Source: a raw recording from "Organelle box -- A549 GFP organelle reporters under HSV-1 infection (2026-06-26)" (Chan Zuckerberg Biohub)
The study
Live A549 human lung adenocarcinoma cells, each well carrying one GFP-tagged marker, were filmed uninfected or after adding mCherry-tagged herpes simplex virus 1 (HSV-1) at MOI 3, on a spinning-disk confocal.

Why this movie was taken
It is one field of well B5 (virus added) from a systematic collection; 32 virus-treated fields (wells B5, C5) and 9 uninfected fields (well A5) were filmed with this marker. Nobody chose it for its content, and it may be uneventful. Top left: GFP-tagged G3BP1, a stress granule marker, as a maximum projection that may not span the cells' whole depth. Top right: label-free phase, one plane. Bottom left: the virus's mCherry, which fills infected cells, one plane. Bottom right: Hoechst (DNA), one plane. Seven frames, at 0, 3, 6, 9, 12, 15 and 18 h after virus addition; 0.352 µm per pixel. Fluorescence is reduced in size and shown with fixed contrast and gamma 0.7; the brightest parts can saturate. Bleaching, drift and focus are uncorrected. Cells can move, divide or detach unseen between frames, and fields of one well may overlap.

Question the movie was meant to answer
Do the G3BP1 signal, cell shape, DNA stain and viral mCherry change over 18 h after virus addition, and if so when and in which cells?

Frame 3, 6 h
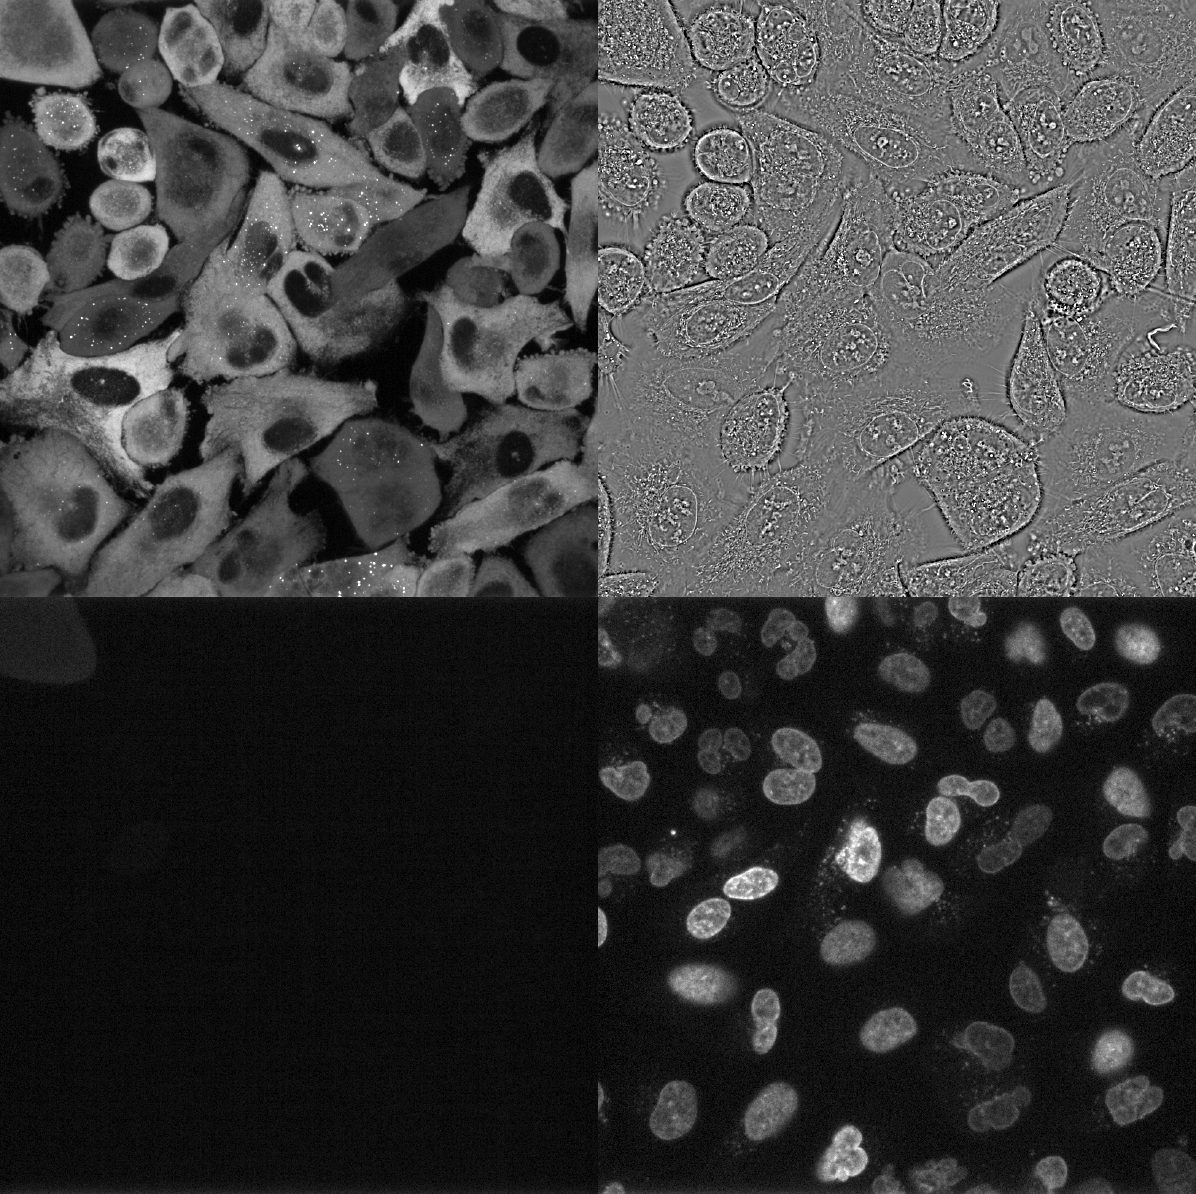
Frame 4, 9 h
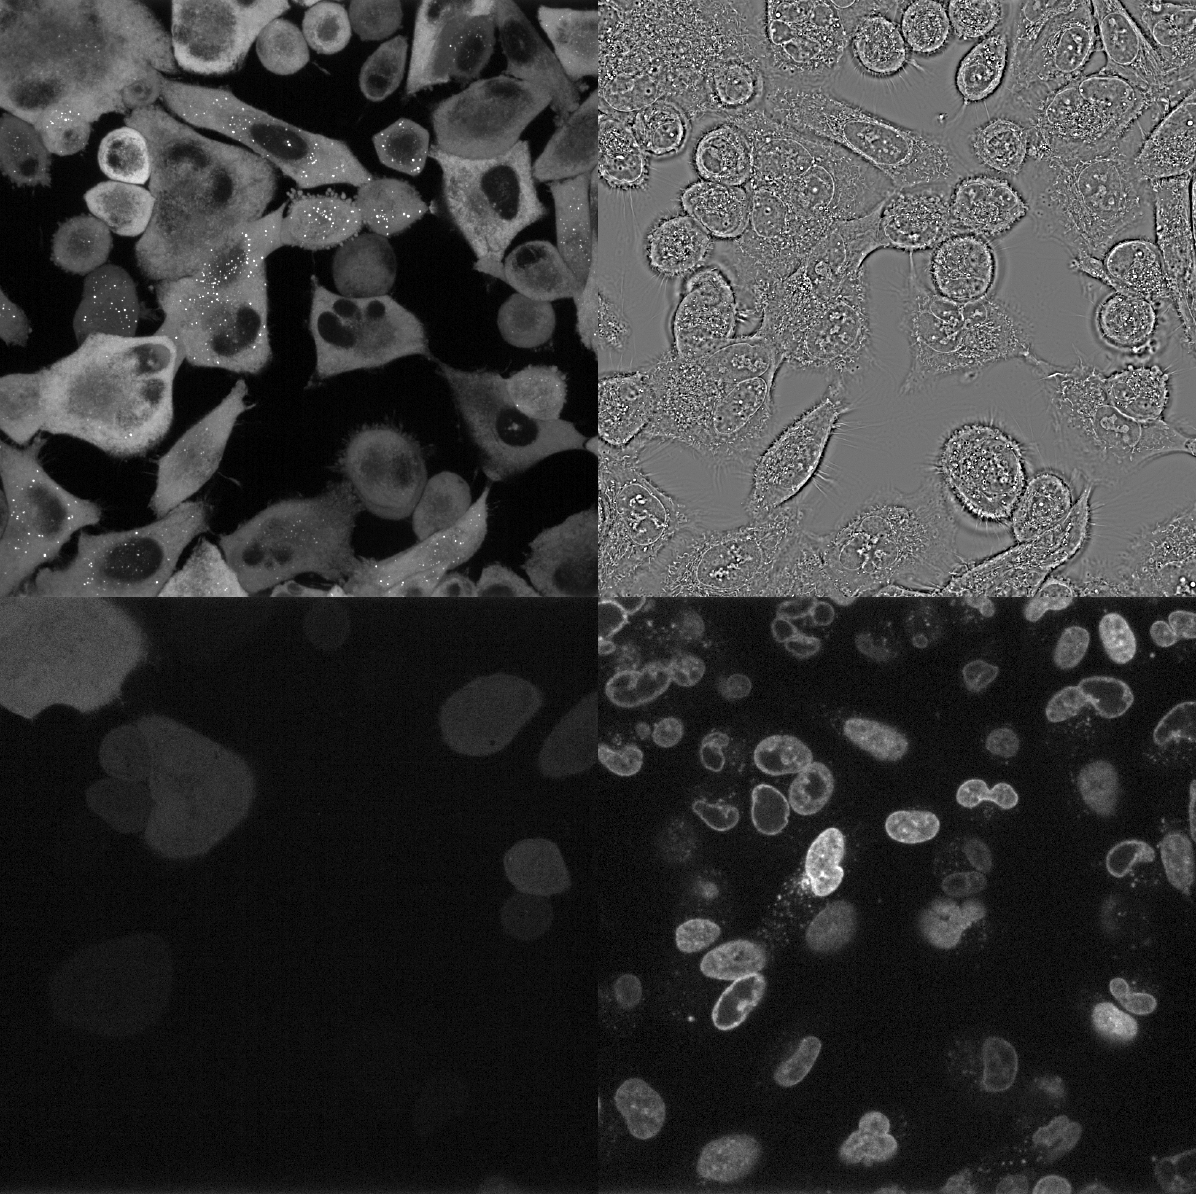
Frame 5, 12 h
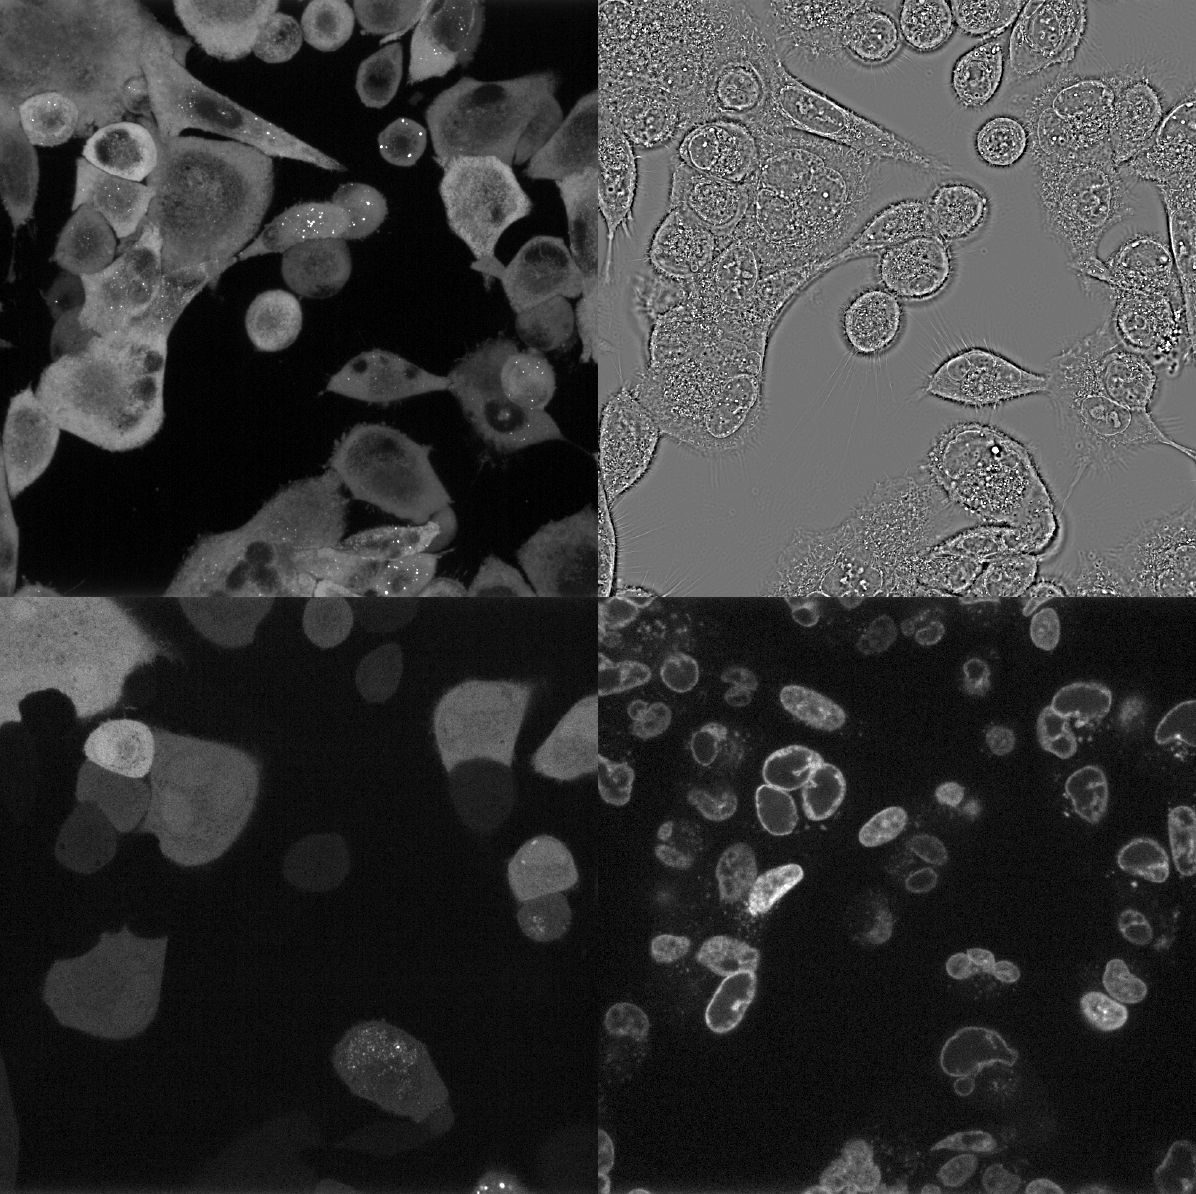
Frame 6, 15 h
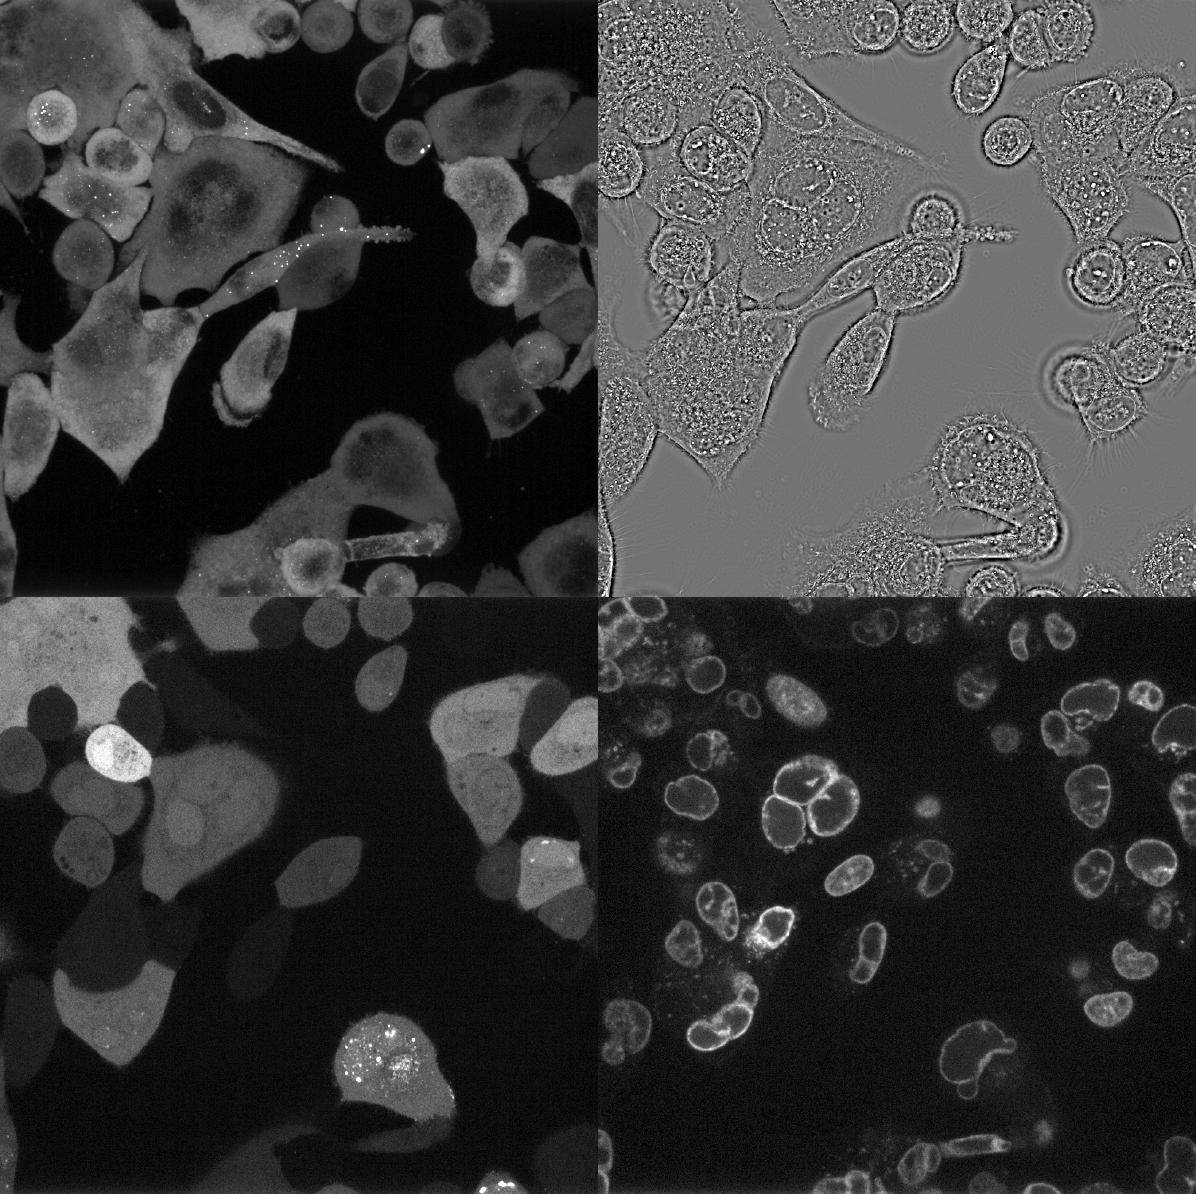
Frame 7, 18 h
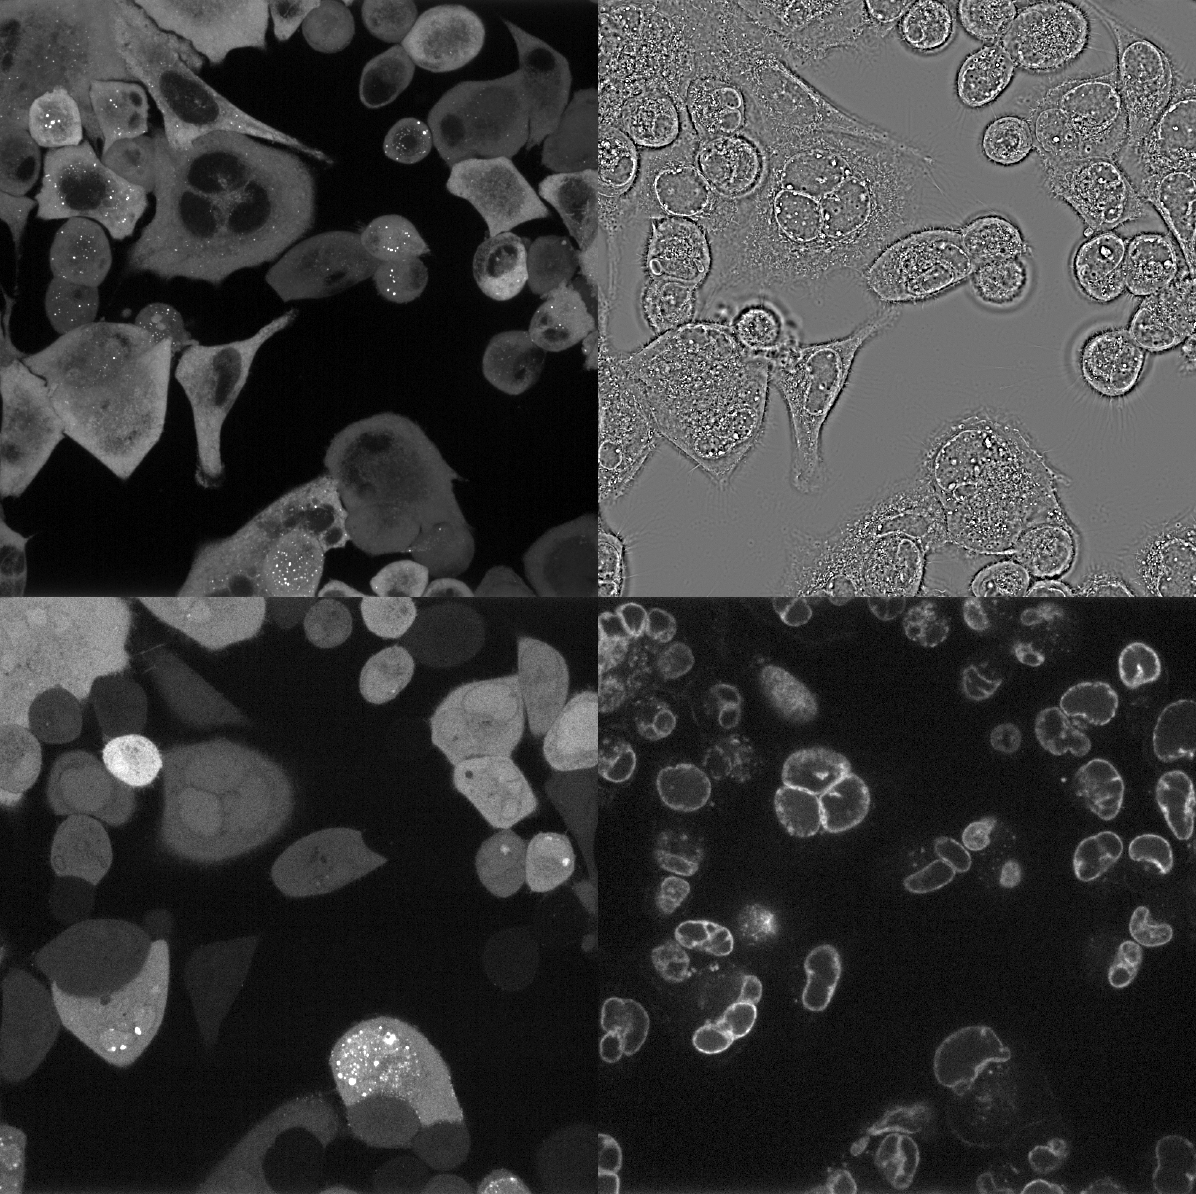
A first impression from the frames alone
G3BP1 granules appear first in cells without detectable mCherry, and some of these cells become mCherry-positive only after the granules thin. Seen: at 6-9 h granules fill cells at mCherry background while the brightest mCherry cells stay smooth. The granule-rich central cell and the elongated upper cell lose most puncta by 12 h and show mCherry only at 15-18 h. Known: HSV-1 encodes antagonists of PKR and eIF2α phosphorylation, and vhs degrades mRNA. Inference: granules may mark cells in which sensing beat the virus and delayed its expression, or abortive infection, or bystander stress. The order of granule loss then mCherry suggests a delay rather than a permanent block. Granules and RNase L-dependent bodies look alike with this marker.

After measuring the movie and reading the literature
Stress-protein dots mark cells with late virus signal
Six to nine hours after herpes virus was added, tiny dots of a stress protein formed mainly in cells without the virus's red signal, and those cells reddened later than smooth neighbours (0 of 18 versus 43 of 92 in the next three hours), but the dots did not reliably fade before the red appeared.

HSV-1 normally suppresses stress granules: reviewed work finds none accumulating with wild-type virus, and late ones without vhs. Here small G3BP1 puncta appear from 6 h in a minority of cells in virus wells. The reader made two claims: they arise in cells without mCherry, and mCherry follows only after they thin.

The second claim fails as a rule. In 13 granular cells whose tracks I could confirm by eye, 6 became mCherry-positive by 18 h, and 3 of these were still granular when they did; two others thinned without turning on. Of the three named cells or groups, two roughly fit, with hand tracking through crowded frames, and one did not become positive.

The first claim holds. At 9 h, across four fields in two wells, 38/131 mCherry-low cells are granular against 3/73 positive cells; two uninfected fields give 2/67. One field (C5_7) shows this by area but not by cell count. By 18 h, 28/225 positive cells are granular, so exclusion is temporary.

A related order is stronger than the reader's. Between 6 and 9 h, 0/18 granular cells turned positive against 43/92 smooth mCherry-low cells; from 9 to 12 h, 2/20 against 27/50. Later steps are not significant. Permutation within fields and most threshold changes preserve it, and viewing the 18 links leaves 0/14 after removing four unsure ones. None of 58 cells positive at 9 h was granular at 6 h.

Whether granules delay the virus is untested. Granular cells have larger, Hoechst-brighter nuclei. Stratifying by area keeps the 6-9 h effect, but matching area and brightness leaves neither step significant, in small samples. Granules may mark less advanced infection. Bystander granules, known for calicivirus, are not excluded: nothing here reports viral genomes and the mCherry promoter is unstated. Most granular cells below threshold at 18 h show faint mCherry, so 'late or weak' is safer than 'blocked'.

GFP is a projection and mCherry a single plane, so overlapping cells could misassign some puncta; 3 h sampling hides short granular bursts. Neither readily explains 0/18 against 43/92 or the uninfected contrast. Puncta are about two pixels wide, so stress granules and RNase L bodies look alike.

The nearest print result is live G3BP1 granule induction by HSV-1 without per-cell virus readout; antiviral signalling in abortively infected cells is known. What is new is the per-cell relation, an association. Imaging every 5-10 min over all 32 fields with ICP4 or genome labelling, and PKR, RNase L and G3BP1/2 knockouts, would decide it.

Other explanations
These overlap; probabilities do not sum to 1.
1. Granular cells are simply less advanced (low dose or cell state) and granules are a passive mark: about 0.35 as the sole account. For: larger, brighter nuclei; matched subset not significant. Against: stratified by field and area the 6-9 h effect remains (0 vs 5.8 expected).
2. Bystander/paracrine granules in cells not yet infected: about 0.2. For: shown for calicivirus, also in A549; 7 of 13 eye-checked granular cells stay below threshold at 18 h. Against: nominal MOI 3 and faint mCherry in several of those 7; effective dose unknown.
3. A brief granular phase in every infected cell: about 0.1. Against: 0/58 cells positive at 9 h granular at 6 h; 0/18 turning on next. Bursts under 3 h cannot be excluded.
4. Artefact of imaging or segmentation: about 0.05. GFP is a maximum projection while mCherry is one plane, so puncta from an overlying cell can be assigned to the wrong cell and a cell out of the mCherry plane can look negative. Against: puncta lie inside outlines of single cells at both steps, large flat positive cells are smooth, rounded negative cells are granular, uninfected fields do not show it.
5. RNase L bodies rather than stress granules: cannot be told apart at about 2 pixels; concerns identity, not timing.

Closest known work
PMC13431489 (opened; nearest): live HT1080 GFP-G3BP1 cells, HSV-1 MOI 1; granules increase at 24-36 h, need replicating virus, accompany low translation, reduced by cGAS inhibition. Same: live HSV-1-induced G3BP1 granules in a subset. Differs: percentages from random fields, no per-cell viral reporter in the passages read. What is left as new: per-cell relation between granules at 6-9 h and later reporter onset in A549.
PMC6570482 (opened): antiviral response confined to a rare abortively infected HSV-1 subset; variable timing. Search for stress granule/G3BP returned no passage.
PMC8976915 (opened): paracrine G3BP1 granules in uninfected neighbours of calicivirus-infected cells; same spatial pattern, bystander rather than delayed.
PMC6070287 (opened): early translation shutoff before ICP4, then recovery, in HSV; no granule data in the passages returned.
PMC4810271 (opened): review; granules do not accumulate with wild-type HSV-1, late granules without vhs. Agrees with smooth mCherry+ cells.
PMC7008361 (opened): small round RNase L bodies in A549.
PMC4926189 (opened): poxvirus antiviral granules with abortive infection.
PMC9925369 (opened): PKR granules and APOBEC3B; no relevant HSV-1 passage.

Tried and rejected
Low spot threshold counted texture (about 1000 per frame, uninfected as high as infected): discarded. Even the strict detector finds 1-6 'granular' cells of 55-80 in uninfected fields. Hoechst rim/core ratio puts mCherry-low cells in virus wells between uninfected and positive, but focus and rounding affect it: not used. Threshold and link variants: 6-9 h held in all 12 (p 8e-5 to 0.01); 9-12 h reached p=0.07 in one. Restricting to cells with mCherry below 0.6: 0/18 vs 35/83 holds at 6-9 h, 2/19 vs 13/34 at 9-12 h gives p=0.054. Granule loss as predictor of onset: not supported. Track other3 347,290, used as an example in my first draft, is a mistrack and is withdrawn.

